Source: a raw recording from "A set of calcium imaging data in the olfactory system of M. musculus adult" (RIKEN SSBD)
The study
In vivo two-photon GCaMP imaging of the adult mouse olfactory system (sensory neuron cell bodies, their axon terminals in glomeruli, and mitral/tufted cells), comparing activity during nasal airflow and during odors at several dilutions.

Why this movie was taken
One of many recordings, here with nonanone 1:100 (dilution inferred from the file name) in a living, tracheotomized mouse. GCaMP3 (brighter when calcium rises) is in olfactory bulb mitral/tufted cells, inferred to be dendrites in glomeruli. Artificial sniffing, one cycle per 0.6 s (inferred). Odor times are not recorded; onset near 55 s is inferred from sampled trials of this series. Both panels show the same 509 x 509 µm field. Left: fluorescence, lightly smoothed. Right: dF/F against the 48-53 s mean, 4 µm blur: black no change, red +30%, yellow +80%, white +150% or more, blue -25%, cyan -50%. 88 frames, 0.429 s apart, 3-frame running mean, 39.9-77.3 s of an 81 s recording. No motion or bleaching correction; detector offset not subtracted. Sniffs are not resolved; fast flicker or banding may be aliasing.

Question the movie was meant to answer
Does mitral/tufted calcium signal change around the inferred odor time, and if so where, when, in which direction and for how long?

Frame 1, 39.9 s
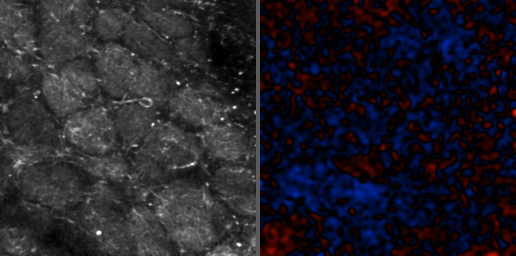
This is the glomerular layer of a living mouse's olfactory bulb, where GCaMP3 reports calcium in mitral and tufted cells. The rounded territories, many of them roughly 80-120 µm across, are probably glomeruli filled with these cells' fine dendritic tufts. Brighter strands within and between them are probably thicker dendrites, and the darker gaps would hold unlabelled periglomerular cells, glia and vessels.

Each glomerulus normally collects axons from sensory neurons expressing one odorant receptor type. Their glutamate depolarizes the tufts, and calcium enters through glutamate receptors and voltage-gated channels. Local interneurons can restrain the same cells, so an odor may raise calcium in some glomeruli and lower it in others. Airflow alone can also drive sensory neurons, some of which are mechanosensitive, so artificial sniffing sets the background on which nonanone will act.

About 15 s before the inferred odor onset, the network appears to be at this sniff-driven baseline. Most of the field shows only fine, noise-like mottling around zero, and no glomerulus is strongly active. One broader patch, about the scale of a glomerulus or two, is weakly below its 48-53 s level, which may reflect slow baseline fluctuation or slight tissue movement. Resting brightness also differs between glomeruli, but expression and depth could explain that as readily as activity.

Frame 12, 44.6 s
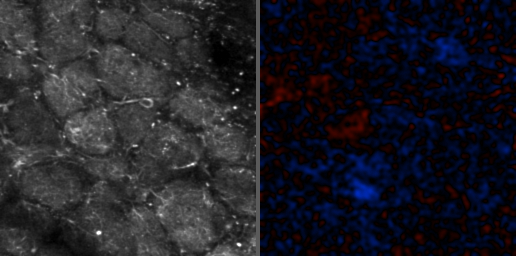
The glomeruli are still in their pre-odor, sniff-driven state, but their baseline is not uniform. Weak rises of less than about 10% come and go within a second or two. One fills a small round glomerulus at about 43 s and has faded by 44.6 s, while the brightest glomerulus swells twice, near 42 s and again from about 43.8 s. Because these patches follow glomerular outlines, they probably reflect shared input to the tufts of sister mitral/tufted cells, though slight movement could contribute. None persists as a clear response.

Two low patches are steadier. One is a compact focus at about -10 to -17%, smaller than a glomerulus, beside a dark interglomerular gap, and the other, weaker, covers a small glomerulus far from it. The broad dip noted at 39.9 s has largely shrunk to that focus, so most of it was transient. Since dF/F is relative to 48-53 s, these tufts are simply dimmer now than they will be then, which need not mean inhibition. Focal drift is another possibility.

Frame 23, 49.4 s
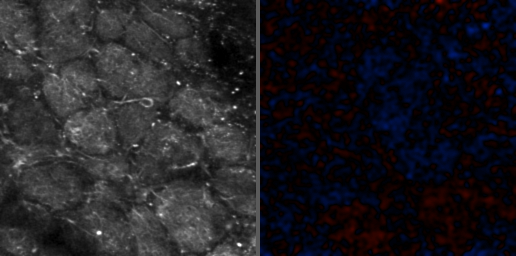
The glomeruli remain in their fluctuating pre-odor state, and the compact low focus not only recovers but briefly overshoots. It stays near -10 to -14% through 46.8 s, is near reference by 47.6 s, reaches about +6% at 48.5 s and settles at reference by 49.4 s, so calcium there probably rose within about a second. The tufts may have regained excitatory drive or been released from local inhibition. The speed and the overshoot argue against slow focal drift, though a small depth shift remains possible.

Elsewhere, weak rises of 10% or less follow glomerular outlines. The brightest glomerulus is intermittently elevated until 46.8 s, and a small round one rises at 46.3-46.8 s and largely fades by 47.6 s, consistent with brief shared input to sister cells' tufts.

By 49.4 s only faint, broad patches within about 5% of reference remain, low across central glomeruli and high in some lower ones. This quiet is partly built in, because 48-53 s defines zero; it does not show that activity has stopped.

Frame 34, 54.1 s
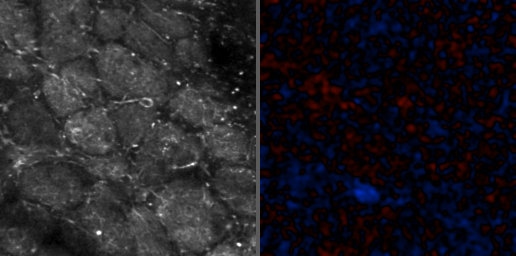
The glomeruli are still fluctuating before the inferred odor onset, and neighbouring ones move independently. The compact focus that recovered near 47 s, a small territory between larger glomeruli, is about -9% at 50.2 s, +10% by 52.4 s, near zero at 53.2 s and -11% at 54.1 s. The oval glomerulus beside it follows more weakly, while the narrow glomerulus on its other side does roughly the reverse, about +5% at 50.2-51.1 s and -5% at 52.4 s. The brightest glomerulus dips at 51.9 s and is slightly raised by 53.2 s.

These changes respect glomerular borders, so sister tufts probably share fluctuating sensory drive and local inhibition. Opposite signs could reflect lateral inhibition, but one swing cannot show it. Opposite signs and reversals argue against uniform drift or bleaching. Aliased sniffs are a poor explanation, since a 0.6 s cycle would beat about every 1.5 s here and be smoothed; local movement could contribute.

The earlier recovery was thus one phase of a fluctuation rather than a lasting release. No sustained response has begun, so a nonanone effect must outlast these few-second swings.

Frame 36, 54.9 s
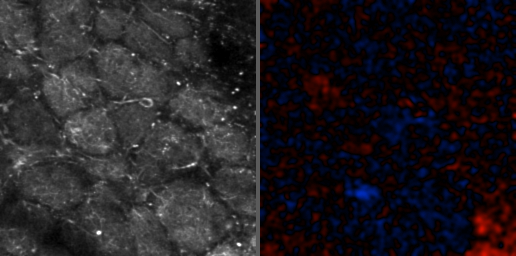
Tufts at the field's edge, in the dim territory beyond the large lower glomerulus, have begun a calcium rise that may be the first sign of the nonanone response. That corner shows no coherent rise at 54.1 or 54.5 s, but by 54.9 s much of it is elevated by roughly 10%, with patches near 20%. The adjoining large glomerulus stays slightly low, so the rise is local rather than a field-wide brightness change.

The timing fits odor-activated sensory axons releasing glutamate onto sister tufts, with calcium entry following within a fraction of a second. This corner need not lead the others, however. If each frame is scanned toward this edge, its tufts are sampled up to 0.4 s after those at the opposite edge, and the running mean blurs the exact start. Only one time point shows the rise, so a spontaneous swing or movement at the edge remains possible until it persists.

Elsewhere, baseline fluctuation continues. The small territory between glomeruli remains low, near -10%, and a strand-rich upper glomerulus keeps a weak rise of about 4%. Both states were present by 54.1 s, so neither is evidence of an odor effect.

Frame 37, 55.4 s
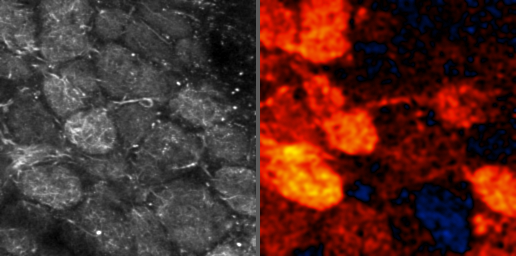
Several glomeruli are now strongly activated together, most likely by the start of nonanone. Between 54.9 and 55.4 s, calcium jumps roughly 60% in the oval glomerulus at the field's left edge, and in the strand bundle capping it. The brightest glomerulus and a right-edge glomerulus rise by about 45%, the upper-left pair by about 25-40%. Their sharp borders fit sensory axons of particular receptor types driving sister tufts together. A thick process near the brightest glomerulus rises by about 20%, so calcium probably enters dendritic trunks as cells depolarize or spike. The running mean blurs order and onset.

The response is selective: many upper-right tufts stay near zero, while part of the large lower glomerulus slips further below reference, to about -6%. That dip could reflect interneuron inhibition or reduced sensory drive, but it is small and needs to persist. Opposite signs rule out a uniform brightness change, and the edge rise seen at 54.9 s persists, strengthening its reading as early odor response.

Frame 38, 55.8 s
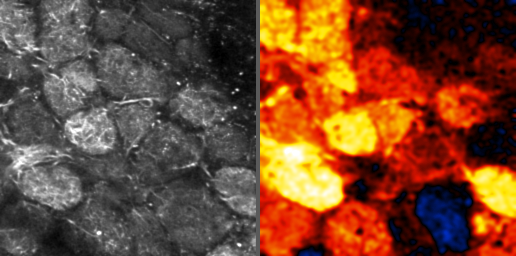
The nonanone-like response is both strengthening and recruiting more glomeruli. Tufts in the left-edge oval glomerulus and its capping strand bundle climb to roughly 120-130%. The brightest and right-edge glomeruli reach about 90% and the upper-left pair about 70%, with some of this ramp due to the running mean.

Other tufts start one frame later. The wedge-shaped glomerulus beside the brightest one goes from about 6% at 55.4 s to 60%, the small compartment from about 3% to 80%, and the large glomerulus above the wedge from near zero to about 30%. The wedge and its brightest neighbour are scanned together and share the same averaging, so the lag is probably real. Weaker receptor activation or a later sniff could delay these tufts, as could slower local excitation. The small compartment now exceeds its adjoining territory, which was already near 25% at 55.4 s, suggesting separately driven glomeruli.

The low part of the large lower glomerulus deepens only to about -8% while its neighbours rise, so inhibition or a loss of sensory drive is plausible, though unproven. The thick process climbs to about 50% while the tissue shifts by less than half a micrometre, so its calcium rise is not explained by movement.

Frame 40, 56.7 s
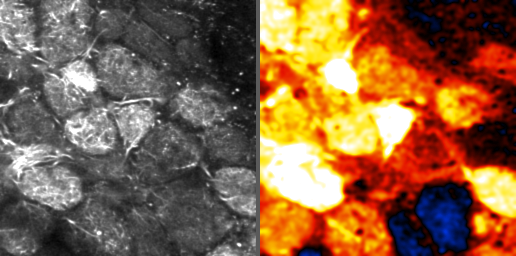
The late-recruited tufts are now overtaking several earlier responders. Calcium in the wedge-shaped glomerulus climbs from about 60% to at least 150% in under a second, as does the small compartment from roughly 80%. The brightest glomerulus instead peaks near 115% at 56.2 s and begins to fall. These different time courses under the same odor suggest that sensory drive and local circuits differ between glomeruli: late ones may gain from successive sniffs or mutual excitation among sister cells, while periglomerular inhibition, receptor adaptation or GCaMP saturation could cap early ones.

A slender process leaving the small compartment brightens by about 40-50% by 56.7 s, and the tapering stalk of the wedge by more than 100%. Neighbouring structures hold still, so calcium has probably risen in dendritic trunks too.

The low territory persists near -10%. A narrow one beside it, separated by a thin boundary, was slightly raised until 56.2 s and now drops to about -6%, a rise followed by suppression. This second decrease developed during the response, strengthening an odor-evoked effect. Inhibition could cause it, but in other work such mitral/tufted decreases nearly always came with reduced glutamate input (PMC8059884), so weaker sensory drive is at least as likely.

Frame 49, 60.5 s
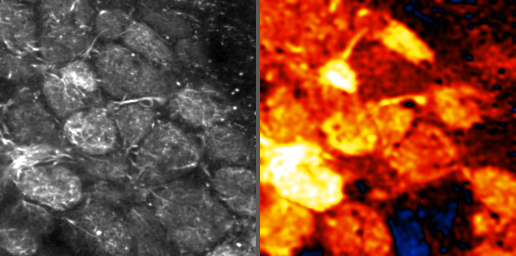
The response is shifting between glomeruli rather than simply ending. Calcium in the wedge-shaped glomerulus falls from at least 150% at 57.1 s to about 60% by 60.5 s, and the upper-left pair and the large glomerulus above the wedge also decline. Meanwhile, a narrow upper glomerulus climbs steadily from about 25% to 85%, and the one below the wedge rises from about 30% to near 40%. Such opposite courses argue against odor removal or bleaching alone. Sensory adaptation and growing interneuron inhibition could curb early responders, while weak sensory drive building over sniffs or release from inhibition could recruit the late one. Glutamate input to mitral/tufted cells can itself adapt in some glomeruli and build slowly in others (PMC8059884).

The left-edge oval glomerulus stays above 100%, so decay differs between glomeruli. The large low territory is back at reference by 58.4-58.8 s, so its dip lasted about three seconds, while its narrow neighbour stays near -8%, suggesting separately controlled suppression.

The thick process declines only from about 80% to the low 60s as the wedge fades further, so it may belong to other cells. Its adjacent loop stays in place, so movement is a poor explanation.

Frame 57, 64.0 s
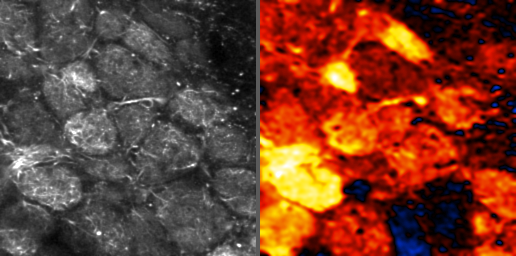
The response is now waning in most glomeruli, gradually and at different rates. Calcium in the small compartment falls from about 130% to 105%, with most of the loss by about 62 s. The left-edge oval glomerulus also drops from about 125% to 100%, the brightest from 66% to 50% and the wedge from 60% to 40%. GCaMP3 lags the loss of activity, but a decline spread over several seconds suggests that weakened input continues. Receptor adaptation, presynaptic inhibition of sensory axons or depression of mitral/tufted output within the bulb could each explain it; in other work bulb output has declined while axon signals stayed fairly stable over repeated odor (PMC8474650).

The narrow upper glomerulus has stopped climbing but holds at about 65-85%, so the decline is not uniform. The slender process fades modestly as its compartment declines, consistent with a link, though a thin process is sensitive to movement.

The narrow low territory stays near -8%, while the large one beside it sits at reference. Suppression in this glomerulus therefore outlasts the excitatory peak, consistent with sustained inhibition or reduced sensory drive. A compact focus beside the oval slips slightly below reference by 64.0 s, but that is within its own pre-odor swings.

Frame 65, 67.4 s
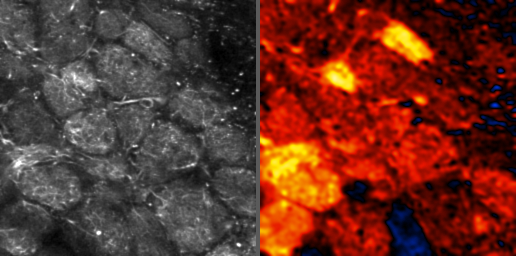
Several glomeruli now lose calcium almost together, turning the slow decline into a step. Through 67.0 s the left-edge oval glomerulus holds near 90%, but by 67.4 s it is about 55%; the brightest glomerulus halves from about 40% to 23%, and the thick process and the glomerulus beyond its loop also drop. The large lower glomerulus, at reference until now, instead jumps to about +10%, and the flattened territory between the round glomerulus and the oval rises from about 20% to 33%.

A shared loss of sensory drive could explain this, most simply because nonanone is being withdrawn, with some tufts released from inhibition. The odor-off time is unknown, but the field barely shifts across the step, so movement is an unlikely cause. The running mean hides the true speed.

The narrow upper glomerulus stays near 65-75% and the small compartment near 80% after its earlier decline, so the loss is selective; the narrow low territory remains near -6%. The glomerulus below the wedge dims to 20% at 65.7 s, recovers to 35% at 67.0 s and falls again, showing that few-second fluctuations continue during the response.

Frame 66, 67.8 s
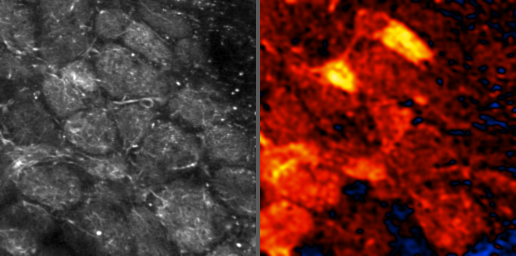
Sensory drive is probably being withdrawn from many glomeruli, as the loss that began at 67.4 s continues selectively. Calcium in the brightest glomerulus falls to within 10% of reference, and in the left-edge oval from about 55% to 30%. Its capping strands and the thick process fade too. The running mean spreads a step over about a second, so the true drop may be sharper.

The wedge-shaped glomerulus holds near 30% and now stands out against its faded neighbours, while the small compartment and narrow upper glomerulus keep strong signals of about 70-80%. Slowly adapting receptors, lingering odor or persistent dendritic depolarization could sustain them.

Other tufts respond to the withdrawal by rising. The large lower glomerulus climbs further, to about 20%, far outside its pre-odor swings, the flattened territory between the round glomerulus and the oval reaches about 40%, and the narrow low territory returns close to reference. This looks like an offset response, from release of inhibition, rebound or axons excited as odor leaves. Tufts in the lower corner, however, drop to about -5%, so the rise is not general. These opposite changes follow glomerular borders, which makes movement alone a poor explanation.

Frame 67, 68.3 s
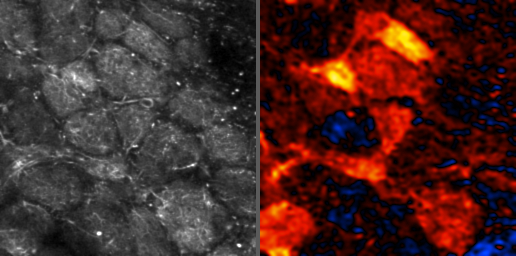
The early responders are losing the last of their odor drive, and one is now slipping below its pre-odor state. Calcium in the brightest glomerulus falls from about 8% to -4% on average, with parts near -10%, while the left-edge oval drops from about 30% to 6%. Reduced sensory drive from adapted axons, persisting periglomerular inhibition or an afterhyperpolarization could cause the undershoot. This glomerulus also dipped before odor, so the undershoot must last to count as an aftereffect.

Some strands capping the oval stay near 25% as its tufts empty, and they run toward the flattened territory between the round glomerulus and the oval, which holds its offset rise near 40%. Some are therefore probably dendrites of other cells passing over the oval, so I was too quick to group them with its response.

The offset rise is shared: the large lower glomerulus stays near 20%, the large glomerulus above the wedge reaches about 23% and some upper-right tufts, silent during the main response, about 10%. The narrow upper glomerulus and wedge hold and the small compartment loses only a little, so drive is not failing everywhere.

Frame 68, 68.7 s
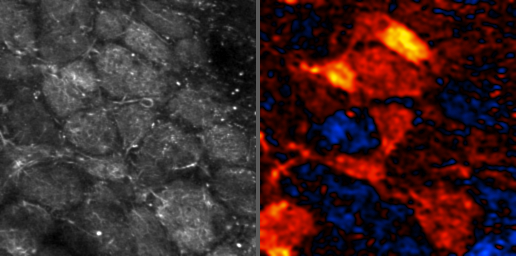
Several early responders are now sinking below their pre-odor activity together, so the undershoot is no longer one glomerulus's swing. The round glomerulus beside the wedge, called the brightest in my earlier notes, reaches about -8% and the dip now fills it almost to its borders. The left-edge oval has fallen to reference or just below it, and the low area extends into small tufts beside it. Because the reference already includes airflow-driven input, adapted sensory axons may be answering sniffs less than before odor; lingering GABAergic inhibition or an afterhyperpolarization would also fit.

The right-side glomerulus beyond the looped process dips to about -5% too. It was strongly excited earlier in the response, as were the round glomerulus and the lower corner, now near -7%, so undershoot seems to follow prior activation, which fits adaptation or a cell-intrinsic aftereffect better than a baseline swing.

The small compartment falls from about 70% to 55%, and the flattened territory between the round glomerulus and the oval from about 40% to 26%, while the narrow upper glomerulus and large lower glomerulus largely hold. A uniform brightness loss therefore cannot explain the undershoot.

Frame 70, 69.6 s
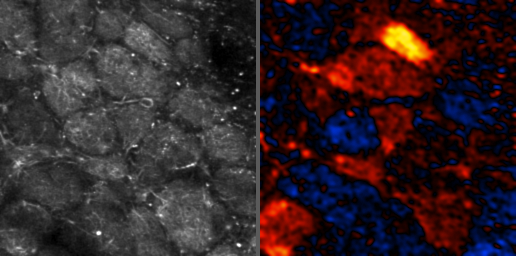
The remaining late responders are now losing their excitatory drive, while the narrow upper glomerulus keeps its own. Calcium in the small compartment falls from about 55% to 30% in under a second, and the territory bordering the narrow glomerulus drops from about 20% to 11%. The wedge falls to about 12%, and the offset rises in the large lower glomerulus and the flattened territory beside the round glomerulus roughly halve. The narrow one stays near 75%. Since the oval's tufts emptied in little more than a second, GCaMP3 can clear quickly here, so these cells probably still receive input from slowly adapting axons or lingering odor, or stay depolarized through mutual excitation.

The slender process fades along with the small compartment, to about 10%, which supports their link. A different strand, entering the compartment from its opposite side, keeps a stronger signal and may carry dendrites of other cells.

The undershoot spreads more continuously across the left-edge oval, now about -5%, and adjoining tufts, but does not deepen in the round glomerulus. That fits sustained inhibition or reduced sniff-driven input, although it has not yet outlasted the few-second pre-odor swings.

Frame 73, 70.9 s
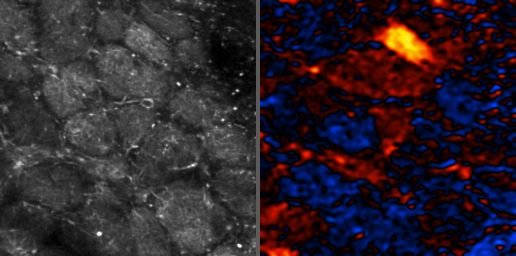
Most remaining responders continue to lose excitatory drive, leaving the narrow upper glomerulus as the main holdout, still near 70%. Calcium in the small compartment falls from about 30% to 11%, so it no longer stands out from the territory around it. The wedge's tufts and the lower-left corner glomerulus fade too, to about 10% or less. The wedge's tapering stalk stays near 20%, perhaps because its trunks remain depolarized or other cells' dendrites pass there.

The large lower glomerulus drops from about 9% to reference, mostly by 70.4 s. Its rise therefore lasted about three seconds. At 20% it was several times larger than any pre-odor swing and it began with the shared loss of drive, so a transient offset response is a better reading than baseline fluctuation.

The round glomerulus stays near -8% without deepening, and the oval's dip holds near -7%. Adapted sensory input or lingering inhibition remains plausible. Paired gains and losses along a bright process accompany a field shift of about 2 µm, so thin structures are weak evidence now, whereas averages over whole glomeruli are little affected.

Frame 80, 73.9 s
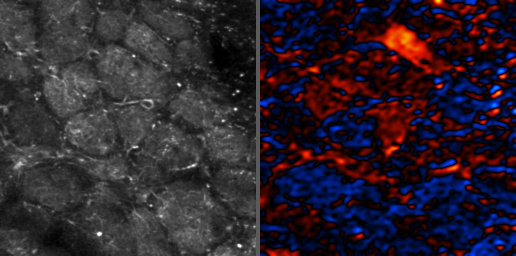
The last strong odor-driven tufts are now losing their excitation. Calcium in the narrow upper glomerulus holds near 65% through about 71.7 s, then falls to roughly 40%. Because this decline takes about two seconds, longer than the drop in the oval took, its sensory axons or mutually excited sister cells probably still supply fading input. The large glomerulus below it and the lower-left corner glomerulus also weaken toward reference.

Suppression is persisting more than lifting. The round glomerulus recovers only slightly, from about -10% to -6%, from about 72.6 s, while the left-edge oval stays near -9% and low areas extend among lower tufts at about -5 to -8%. Lingering inhibition or weak sniff-driven input would fit, as would resumed baseline fluctuation.

The strand-rich territory beside the small compartment, the other half of that divided structure, rises from near reference to about 10%, within reach of its pre-odor swings, and the wedge edges up to about 13%. The tissue has shifted by nearly 3 µm, which explains the paired gains and losses at small bright structures near the right edge, so these weak changes are less secure than the narrow glomerulus's decline.

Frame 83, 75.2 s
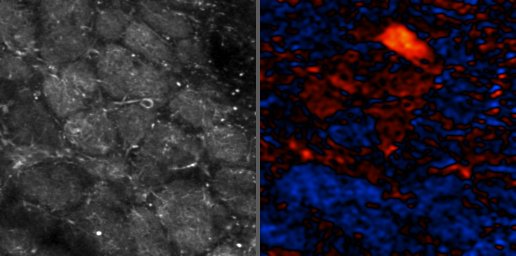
The left-edge oval glomerulus remains suppressed: its tufts show an even dip of about -10%, and tufts below it pass from reference to about -7% by 75.2 s. The dip began near 68.7 s, so it has now outlasted the few-second pre-odor swings. The tissue shift roughly halves meanwhile, and the paired gains and losses at the bright process near the right edge shrink, yet the dip stays, so movement is a poorer explanation. Lingering periglomerular inhibition or adapted axons answering sniffs weakly would fit; bleaching could add to the dip, but not alone while other tufts stay at or above reference.

The narrow upper glomerulus levels off near 35-40%, so the loss I described at 73.9 s has slowed. Its cells probably still receive slowly adapting input or excite one another. The wedge's tufts fade from about 13% to 6%, while the strands capping the oval barely change. The round glomerulus stays slightly low, near -5%, its recovery incomplete.

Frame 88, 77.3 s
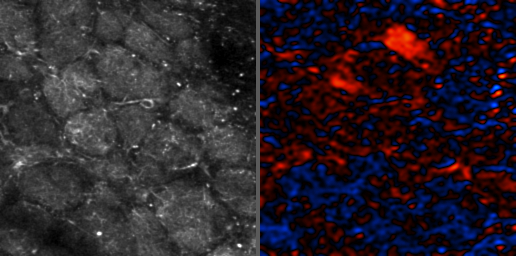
Most glomeruli are drifting back toward their pre-odor balance as both excitation and suppression fade. Calcium in the wedge rises slightly to about 10% at 76.0 s, then falls close to reference by 77.3 s, leaving a weak signal in its stalk. The neighbouring round glomerulus returns from its dip to near reference over the same seconds. The left-edge oval's dip also becomes shallower, from about -10% to -5%, and patchier. Inhibition probably wanes or airflow-driven input recovers, although baseline swings could contribute.

Recovery is uneven. The narrow upper glomerulus slips to roughly 30%, more than 20 s after the response began, consistent with slowly adapting input or mutual excitation. The flattened territory between the wedge and oval, active around the withdrawal of drive, turns low by 76.4 s, near -5%, and stays there. The small compartment instead strengthens again, from about 9% to 19%, with parts above 30%. Renewed local or sniff-driven excitation is possible; slight movement could add to it but does not readily account for a rise across the compartment. Nonanone's probable effect therefore outlasts the main peak without leaving a uniform state.

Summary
Odor-activated sensory axons excite mitral/tufted tufts in glomeruli, while local interneurons restrain them, and GCaMP3 reports the resulting calcium. From 39.9 to 54.5 s the tufts showed only weak swings, mostly under 10% and lasting a few seconds, probably reflecting airflow-driven input and local inhibition. A faint edge rise at 54.9 s became strong, selective activation by 55.4 s in the left-edge oval, round, upper-left and right-edge glomeruli, while part of the large lower glomerulus dipped to about -10% and recovered by 58.8 s.

Other tufts joined late: the wedge and small compartment started by 55.8 s and passed 150% by 56.7 s, and the narrow upper glomerulus climbed until 60.5 s and held. Many early responders lost calcium together at 67.4-67.8 s, probably as sensory drive fell, while the large lower glomerulus and a flattened territory beside the round one rose for about three seconds. Several early responders then dropped 5-10% below reference. By 77.3 s most were near baseline, but the narrow glomerulus remained near 30% and the small compartment had turned up again to about 20%.

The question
Largely yes for where, when, direction and duration; the cause is less certain. Calcium changes clearly around the inferred odor time: compare 39.9 with 55.4 s. Rises from about 20% to more than 150% dominate, follow glomerular borders and mostly last about 12 s; the narrow upper glomerulus stays raised for more than 20 s (64.0, 69.6, 77.3 s). Decreases are small, about -10% in lower glomeruli during the response (56.7, 64.0 s) and -5 to -10% in early responders afterward (69.6 s). Two other nonanone recordings of this field show nearly the same onset, step down, offset rise and undershoot at the same times, which argues against chance swings or movement, although the tissue shifted by up to 3 µm near 74 s. Nonanone is the likely cause, but without recorded valve times or an air-only control it is not proven.

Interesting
1. One rounded territory divides functionally. Its left part responds at 55.4 s, but its right part, the small compartment, starts one frame later and dominates at 64.0 s. It may be two glomeruli with different receptors. Confidence is fairly high for separate responses, low for receptor identity; depth stacks, odor panels and labelled sensory axons could test it.

2. When the main drive falls, some tufts rebound and others undershoot. The large lower glomerulus rises to about 20% at 68.3 s; the round, oval and right-side glomeruli then lie below reference at 69.6 s after strong activation. Release from inhibition could explain the rise. Adapted axons may answer airflow weakly, or inhibition may linger, to explain the undershoot; in other work mitral/tufted decreases usually matched reduced glutamate input (PMC8059884). The events recur in repeat recordings, their causes are not settled. Axonal calcium or glutamate imaging, airflow pauses and local GABA-receptor blockade could separate these.

3. The narrow upper glomerulus starts late and outlasts its neighbours. Slowly adapting axons, lingering odor or mutual excitation among sister cells could sustain it. The timing is clear, the mechanism a guess. Simultaneous axon and tuft imaging with measured odor concentration, then local glutamate-receptor blockade once axon input has ended, would help distinguish them.

